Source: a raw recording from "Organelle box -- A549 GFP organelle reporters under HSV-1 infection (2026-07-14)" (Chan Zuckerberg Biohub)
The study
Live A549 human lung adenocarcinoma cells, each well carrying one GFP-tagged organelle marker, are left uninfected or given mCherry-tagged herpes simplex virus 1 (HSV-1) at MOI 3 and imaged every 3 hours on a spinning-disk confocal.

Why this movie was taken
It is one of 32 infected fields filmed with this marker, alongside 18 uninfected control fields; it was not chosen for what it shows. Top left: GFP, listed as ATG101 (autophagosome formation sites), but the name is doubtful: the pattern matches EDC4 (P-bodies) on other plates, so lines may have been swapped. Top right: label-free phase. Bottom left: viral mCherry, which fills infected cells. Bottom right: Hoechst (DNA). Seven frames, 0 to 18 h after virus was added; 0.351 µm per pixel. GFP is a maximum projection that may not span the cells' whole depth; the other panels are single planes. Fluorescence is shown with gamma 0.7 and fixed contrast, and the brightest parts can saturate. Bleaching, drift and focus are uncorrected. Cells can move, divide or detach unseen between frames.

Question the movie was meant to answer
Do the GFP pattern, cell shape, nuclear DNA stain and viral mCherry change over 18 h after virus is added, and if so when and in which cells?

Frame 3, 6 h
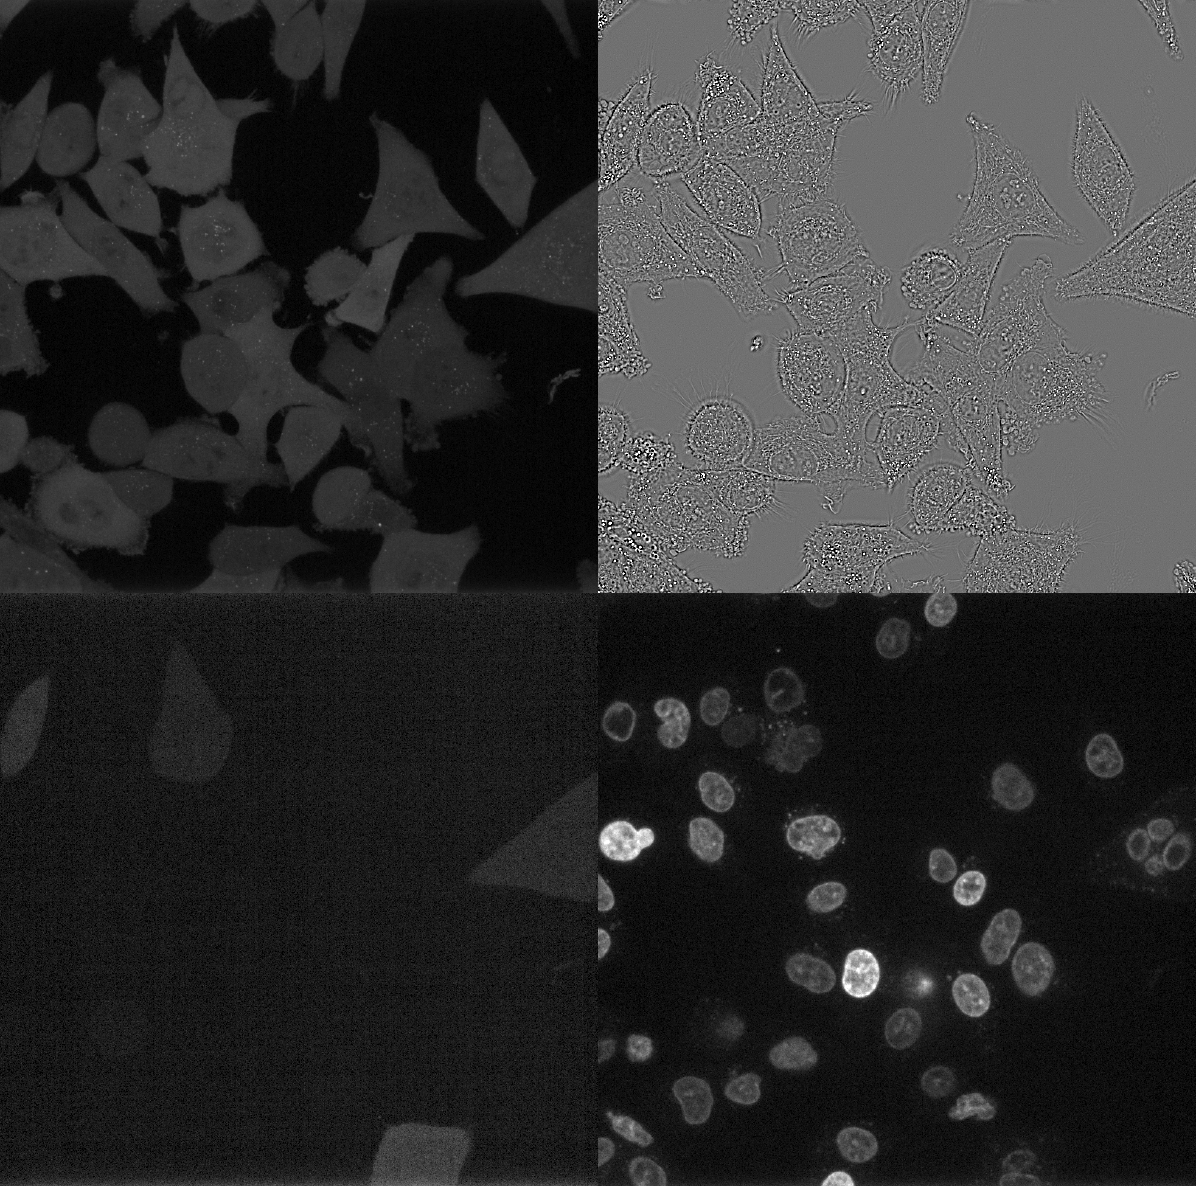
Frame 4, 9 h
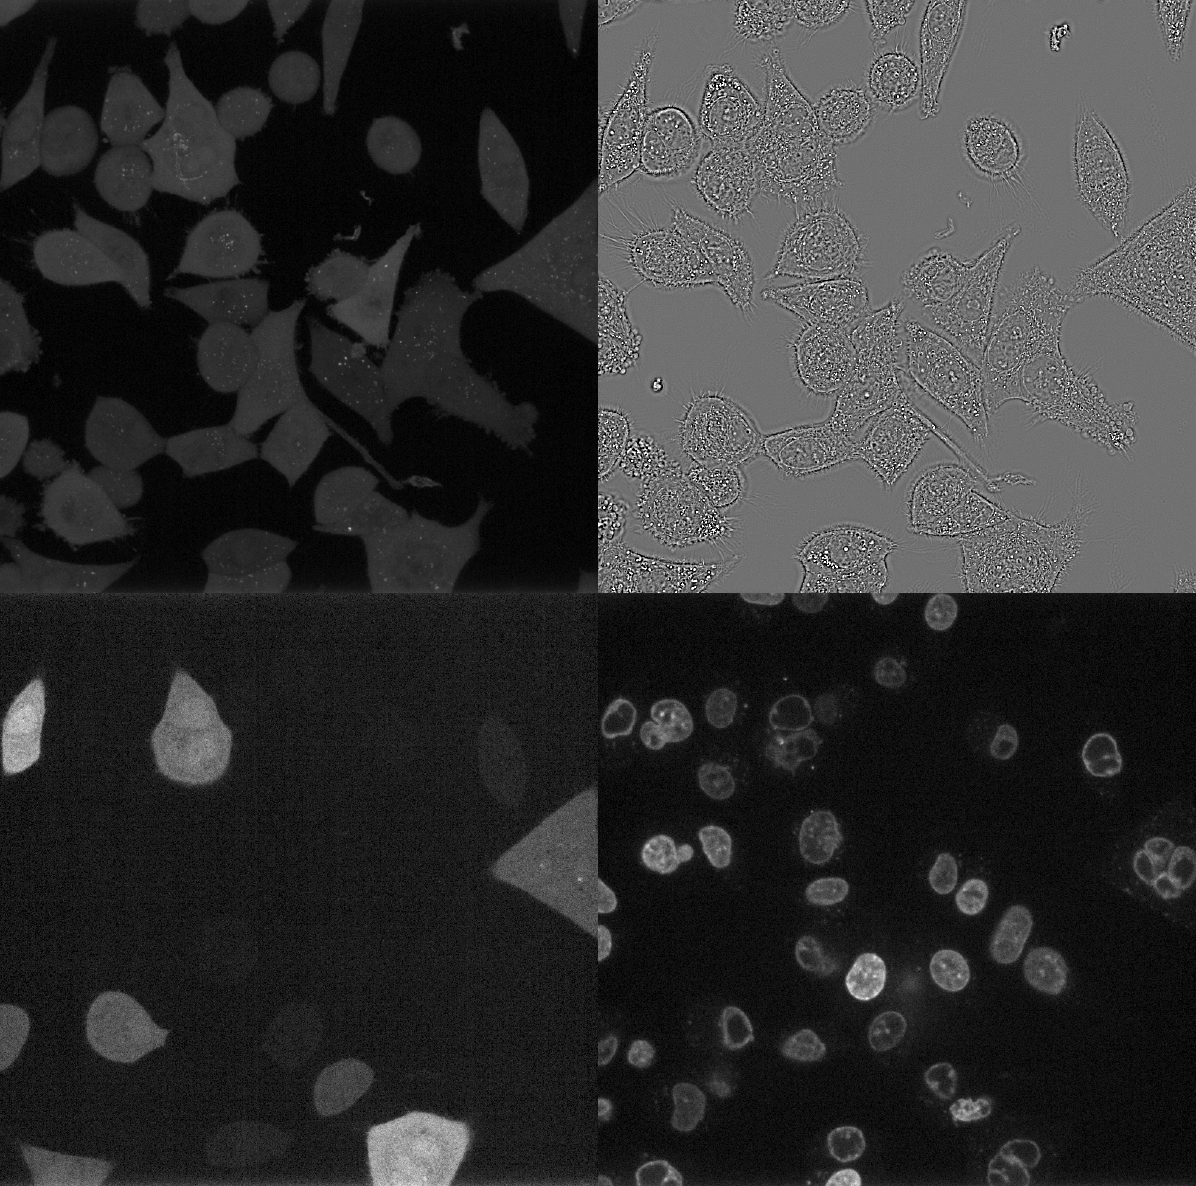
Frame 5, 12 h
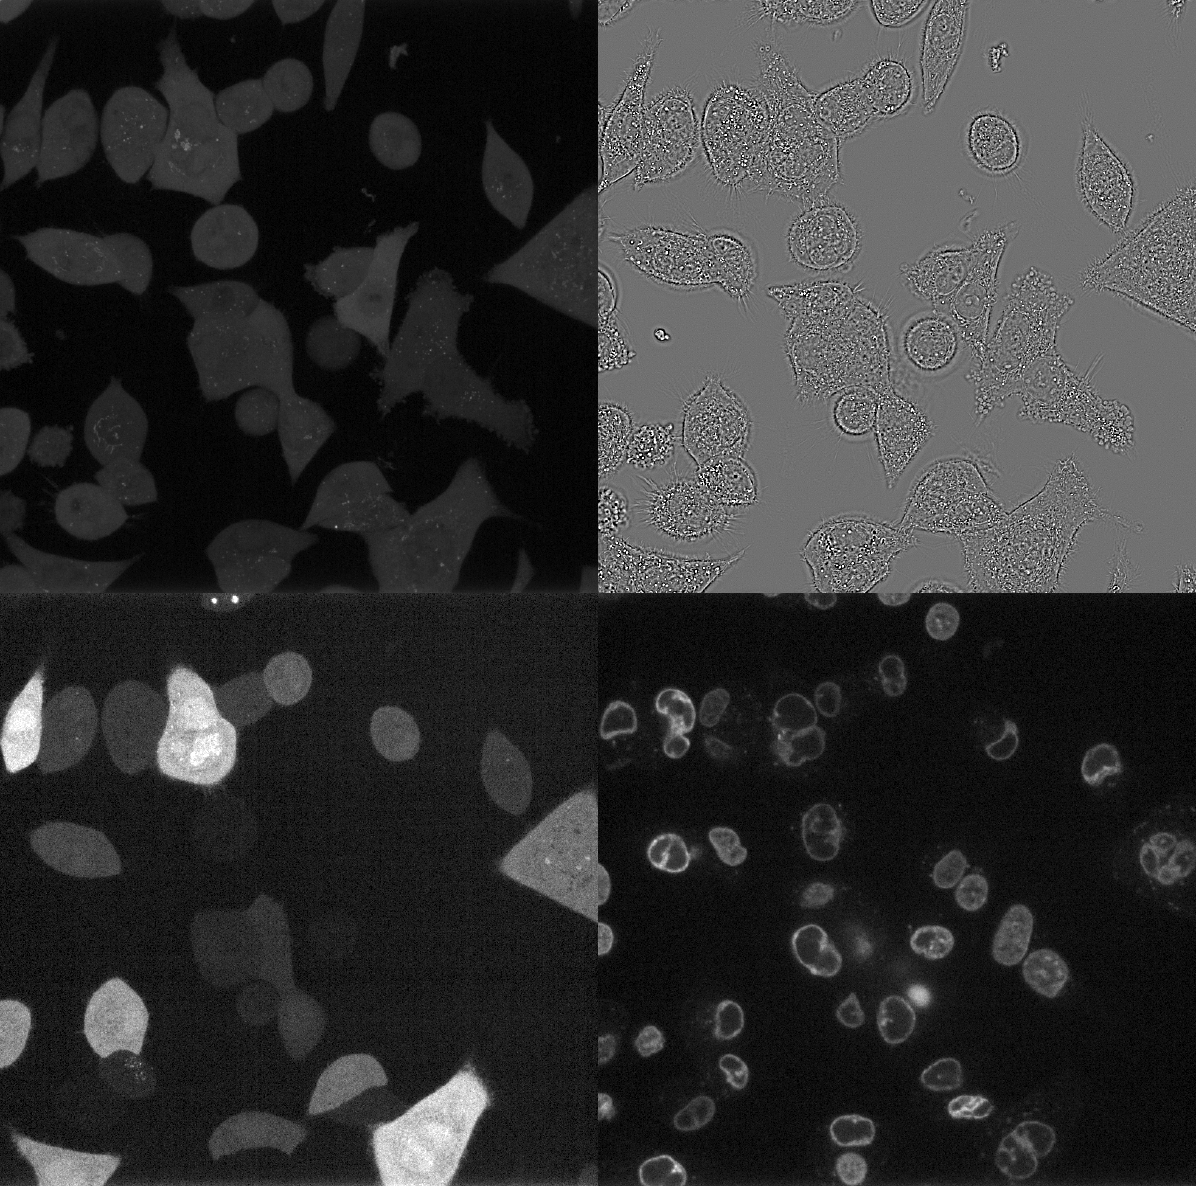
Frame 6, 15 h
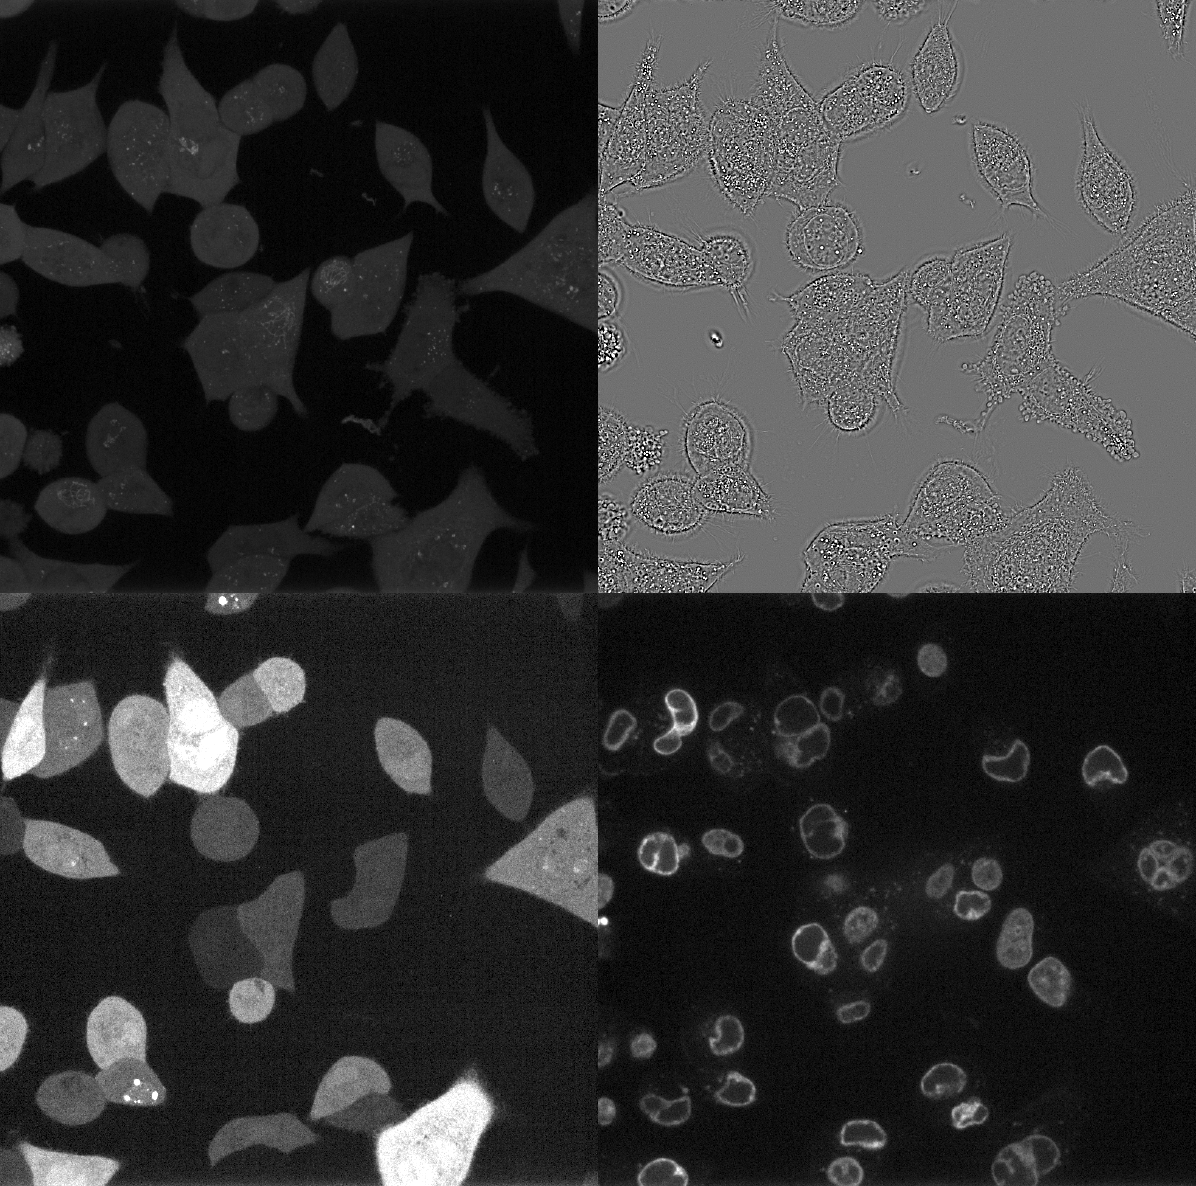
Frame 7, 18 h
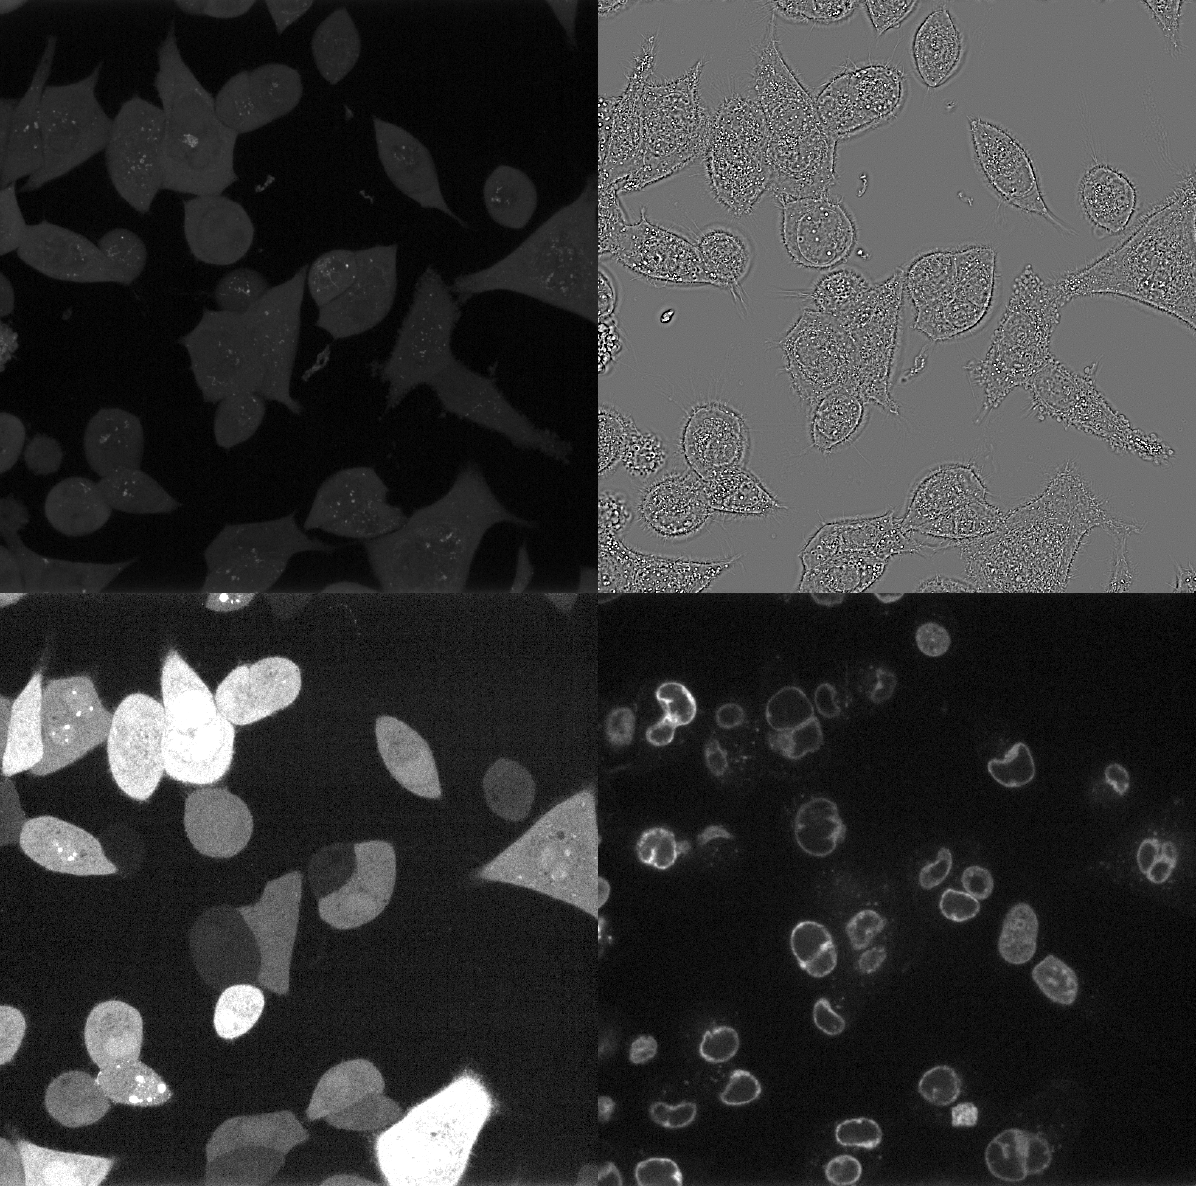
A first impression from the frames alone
Curved, strand-like GFP structures form in infected cells, can precede visible reporter and can disappear. Diffuse GFP with small puncta gives way in some cells to curved strands. They occur at high and low mCherry levels, and at 15 h are densest in a round cell with no clear mCherry, which turns faintly positive with rim-like chromatin at 18 h. In the central group they are largely gone by 18 h. Neither P-bodies nor autophagosome initiation sites normally look like this. Two uninfected fields show no comparable strands. Remodelled membrane, filament-like condensates or protein aggregates are guesses, and the marker identity is doubtful.

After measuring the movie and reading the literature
Some herpes-exposed cells briefly show curved GFP strands
In 13 cells across four virus-treated fields, a GFP marker that is normally diffuse with small dots gathered into curved strands; in the cells followed, most strands appeared near the time the viral reporter did, and some later vanished or shrank to clumps, but what the strands are is not known.

Untested first: there is no z-stack, tubulin or membrane label, or confirmed tag here, and no naive scorer or matched rounded controls were used. What the strands are, and whether the virus causes them, is therefore open.

In uninfected A549 cells the marker is diffuse with small round dots, and a few dim cells carry large bright dots. In four infected fields from two wells I found 13 cells with clear curved, often branching strands, many near or over the nucleus. Five are in the main movie, so the first reader's observation stands. Cells per field were not counted, so no frequency is claimed.

Strands can be short-lived. The pointed cell has dots to 6 h, strands at 9 h and one clump beside the nucleus by 15-18 h. The central cell shows them only at 15 h. A large D3_4 cell also goes from dots to strands to clumps as reporter rises.

Of 8 cells followed, strands appeared one frame after reporter first rose in 4, in the same frame in 1, before it in 2, and with no reporter at all in 1. The round cell at 15 h had mCherry (28) within the spread of cell-free patches (27.0 +/- 1.3).

Evidence against a strict link to infection: the D3_6 spindle cell keeps strands for three frames with no reporter and undisturbed chromatin; a C3_6 cell has a cage at 3 h and a faint curved line at 0 h; one uninfected B3_8 cell has one faint short line. Automatic strand-length totals did not separate infected from control and often ran higher in controls. Path continuity overlaps the control tail. In shuffled crops, 7 of 32 infected and 0 of 16 control were called strands, but I had already seen 5 of those 7 cells. Enrichment in infected fields is thus likely, not measured.

The GFP panel is a maximum projection. It could join puncta or sheet edges from different depths; the best strands branch and look unbroken at pixel scale, which makes this unlikely for all of them but does not exclude it.

The nearest paper opened, PMC2882321, shows ICP0 lines around the nucleus on bundled microtubules that break into globular bodies in HSV-1-infected Vero cells. That resemblance makes a reorganised scaffold my first choice (35%), ahead of membrane (30%) and aggregates (15%). What remains new is such strands in a host reporter listed as ATG101 or possibly EDC4; a short search found no report of it, and the record has no paper. Sequencing the tag, z-stacks, and tubulin and membrane co-labelling would decide.

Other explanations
1. Membrane remodelling (autophagy-initiation membrane, ER or nuclear-envelope folds, Golgi or endosomal tubules). About 30%. For: cage-like and branching shapes, juxtanuclear end point; ATG101, if the label is right, acts at membranes. Against: phase shows no obvious matching structure, though phase is one plane. Untested: no membrane marker.
2. Filament-like condensate or aggregate, host or viral. About 15%. For: KSHV ORF61 makes filamentous aggregates. Against: the same paper says HSV-1 ICP6 aggregates look globular. Untested.
3. Rows of puncta, or edges of folded sheets, joined by the maximum projection. About 10%. For: continuity overlaps the control tail. Against: the best strands look unbroken and branch at pixel scale, and puncta-rich control cells gave 0 of 16 strand-like crops. Decisive test, the raw z-stack, is not available here.
4. Stress, rounding or a rare normal structure, independent of infection of that cell. About 10%. For: the reporter-negative D3_6 cell, the early C3_6 cage cell, the faint uninfected line. Against: nothing comparable in two control fields. Rounded uninfected cells were too few to match.
mCherry bleed-through is not supported: strands occur with no detectable mCherry, and mCherry puncta lie elsewhere.

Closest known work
PMC2882321 (opened): nearest. GFP-ICP0 in HSV-1-infected Vero cells forms transient linear arrays around the nucleus on bundled microtubules, then globular bodies. Same: virus, perinuclear lines, transience, globular end state. Differs: viral protein tagged, Vero cells, dispersal in minutes. Left as new: the same kind of shape in a host reporter listed as ATG101 or possibly EDC4, in A549 cells.
PMC12282084 (opened): KSHV and MHV-68 ORF61 form filamentous aggregates; KSHV ORF61 holds APOBEC3B in them. Same: elongated herpesvirus-induced structures. Differs: virus and protein; it calls HSV-1 ICP6 aggregates globular.
PMC10862950 (abstract only): Ebola VP35 binds EDC4; no strands in the abstract.
PMC4403807 (abstract only): HSV-1 and autophagy levels; no strands in the abstract.
PMC5850386 (title and abstract only): alphaherpesviruses and the cytoskeleton.

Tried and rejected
Hessian and two symmetric-ridge strand-length totals per field: none separated infected from control, and controls often scored higher, because cell borders and dense puncta pass the filter. Shuffled-crop review: in favour, but imperfectly blind. Path continuity: typical values favour strands, upper tails overlap. Checks returned no output, probably timed out; rerun in simpler form as checks. Saturation does not explain the strands: from 9 h GFP grey levels peak at 178-191 of 255. Not run: a naive blind scorer, per-cell frequency, all 50 fields, other EDC4 plates, matched rounded controls, raw z-stacks.

